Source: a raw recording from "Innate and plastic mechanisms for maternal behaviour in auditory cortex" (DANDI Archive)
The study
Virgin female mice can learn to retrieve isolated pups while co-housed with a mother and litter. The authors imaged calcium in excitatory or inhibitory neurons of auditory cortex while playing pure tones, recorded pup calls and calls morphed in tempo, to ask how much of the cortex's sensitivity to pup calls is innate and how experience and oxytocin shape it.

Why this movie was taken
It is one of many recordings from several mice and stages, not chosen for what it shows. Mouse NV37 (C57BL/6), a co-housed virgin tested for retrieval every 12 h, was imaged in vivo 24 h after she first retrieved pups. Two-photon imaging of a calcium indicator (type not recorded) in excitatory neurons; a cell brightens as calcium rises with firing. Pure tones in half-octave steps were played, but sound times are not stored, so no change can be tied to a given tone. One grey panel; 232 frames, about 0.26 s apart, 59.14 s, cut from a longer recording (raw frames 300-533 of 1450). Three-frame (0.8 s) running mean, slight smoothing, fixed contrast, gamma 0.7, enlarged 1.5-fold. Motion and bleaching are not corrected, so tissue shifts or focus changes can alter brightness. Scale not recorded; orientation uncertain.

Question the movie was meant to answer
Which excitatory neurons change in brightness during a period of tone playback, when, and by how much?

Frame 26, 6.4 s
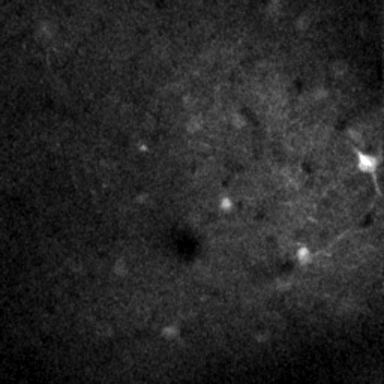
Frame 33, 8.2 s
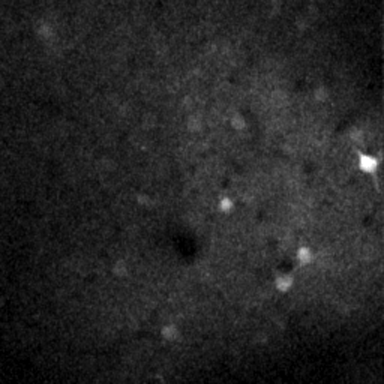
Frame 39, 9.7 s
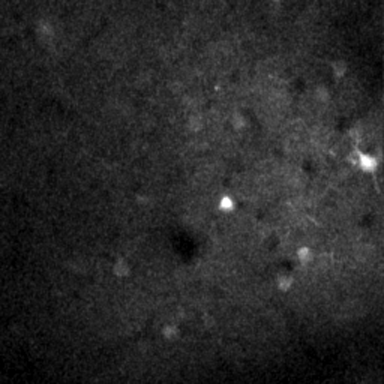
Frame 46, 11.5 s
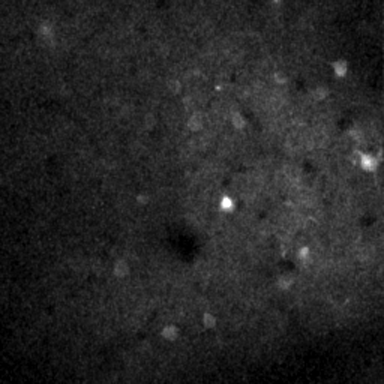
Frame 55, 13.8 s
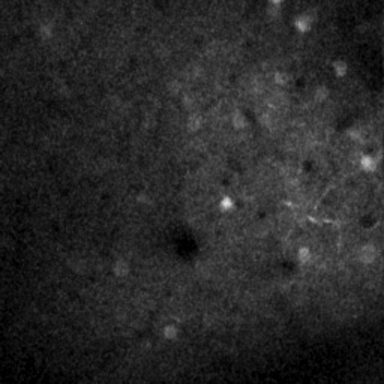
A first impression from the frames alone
One dendritic segment lights in at least four separate episodes, each time with a different set of branches. Seen: a short bright segment appears at nearly the same place at about 6.4-6.7, 9.7-10.0, 13.3-16.9 and 37.1-37.9 s. The notes treat these as separate fine processes. The active branches differ. At 13.8 s the extension toward the tissue edge and a downward branch are bright. By 15.1 s that downward branch is gone and a fork at the opposite end is bright. At 6.7 and 9.7 s only short pieces show. No soma in the plane shares this time course. Established: cortical dendrites can support branch-restricted calcium events as well as calcium from back-propagating spikes. Inference: this may be one arbor whose branches are recruited selectively by different inputs, which would matter for how tone inputs are mapped onto dendrites.

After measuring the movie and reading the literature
Two touching neurite groups can flash independently
What looked like one dendrite lighting different branches each time is mostly two adjoining groups of fine neurites that lit alone in 9 of 12 clear events and together in 3, in two recordings of one mouse; whether they belong to one neuron or two could not be tested.

The claim needs both groups of neurites traced to a cell body, an axial-motion reference, and sound times. None could be had: there is no structural stack, and only 59 s of one plane was available. So whether this is one arbor stays open.

What is seen is solid. After registration two bright pieces about 30 px apart, the core, light in 4 of 4 listed episodes, 8 to 32 times the spread of empty neuropil for the brighter piece. A fifth, missed core event at frames 124-127 falls in image motion. The tail-to-core ratio is near zero at frames 38-44, 0.73 at 54-57, 0.27 at 59-64 and 2.8 at 147-149.

The branches do not form a new set each time. Most belong to two groups: the core with its upper-right branch, and a horizontal tail with its downward branch. The upper fork is looser.

An earlier session of the same mouse shows the same neurites. Its two core beads correlate at 0.94, while the tail's start, 12 px away, correlates with the nearer bead at -0.03. Over both movies I count 12 clear events: 6 core-only, 3 tail-only and 3 joint. It repeats in 1 of 5 other movies, the only one found to show this field.

Processing is an unlikely source. The three-frame mean blurs timing by about 0.8 s but cannot make pieces 12 px apart light separately for many frames. Single-plane imaging is the real weakness: crossing neurites look joined, and tissue can move axially. Static texture is more alike than usual between contrasting parts of episodes 3 and 4, and its whole-field version detects the known shift. But episodes 2 and 3 are less alike than usual, and the local version is less sensitive. Small local movement is not excluded.

I favour two cells' neurites meeting, about 60%, because independence runs both ways. Against it, 3 of 12 events are joint, the core is weakly lit during some tail-led frames, and core and tail correlate above chance in this movie, though not in the other. Their headings differ, but at different places and with some overlapping intervals, so a bend would do. One arbor with independent branches keeps about 22%.

The nearest opened paper, PMC9233502, reports occasional single-branch events in traced auditory-cortex dendrites. What is left as new is one untraced pair keeping its grouping across two sessions. The source paper could not be opened.

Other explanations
(1) One arbor with branch-restricted calcium events, about 22%. For: apparent continuity and 3 of 12 joint events, above-chance correlation in main, ratios changing within one event, no parent soma in view. Against: 9 of 12 events one-sided in both directions. Deciding test (tracing) not possible.
(2) Axial movement bringing different pieces into focus, about 12% as the main cause. No axial reference exists; only static texture could be used. For: one uncorrected plane; E2 versus E3 late is less alike than usual (27th percentile whole field, 18th local); f124-127 lies in image motion. Against: E3 early/late 82nd and 74th percentiles, E4 early/late 79th and 75th, while the known shift at f115-123 gives the whole-field minimum (0.672; mean 0.728, SD 0.019); the local version puts its minimum elsewhere (f220) and is less sensitive. In rec_15980961 lateral shifts stay within 0.6 px and core-only versus tail-only texture is average (49th percentile, but only 1,299 px).
(3) Different calcium decay in branches of one cell, about 4%. Against: the tail drops before the core in E3 but outlasts it in E4, and tail-only events exist.
(4) Noise, display or splicing, about 2%. Against: z 8-32 for the core, no repeated or spliced frames.

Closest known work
Nearest: PMC9233502 (opened), L2/3 dendrites of mouse auditory cortex during tones; branches traced to one neuron usually behave alike, but auditory-evoked events are occasionally confined to one branch. Same: area, calcium signal, branch-restricted events. Differs: traced, registered, anaesthetised, sound times known. Left as new here: only that one untraced pair of neurite groups keeps its grouping in two sessions of one mouse.
PMC6821494 (opened): motor cortex with 3D motion correction; most transients global, with branch-specific persistence and one putative independent branch event shown. Differs: identified arbor.
PMC6974354 (opened): V1 L5 tufts; on average 3% of transients branch-specific, limited to the smallest. This argues against large independent events in one arbor.
PMC6664352 (opened): review; apparent branch-specific signals may be incompletely seen global events.
PMC4476301 (Cichon and Gan 2015): not available, known only as cited in the others.

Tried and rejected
NMF (4 components) gave a core map and a tail/down map but mixed in neighbours; used only as a lead. Edge neuron as parent rejected: fires at f216-221 without the core. Soma at (298,184) in rec_15980961 rejected as sole driver: core fires without it at f70-72, and it fires at f218-223 without the core; it is, however, active with the core at f33-36 (z4.7) and f47-52 (z3.0). PCA of static texture was hard to interpret and was replaced by lagged block similarity. Two automatic scans were too strict or missed the known case. A simple threshold detected only 2 core and 2 tail events in main, so fixed windows with translated-ROI nulls were used; the weaker episodes depend on that choice. In rec_15980961 one distal tail ROI stayed dim (peak z3.8), so the tail there rests on its start and downward branch.

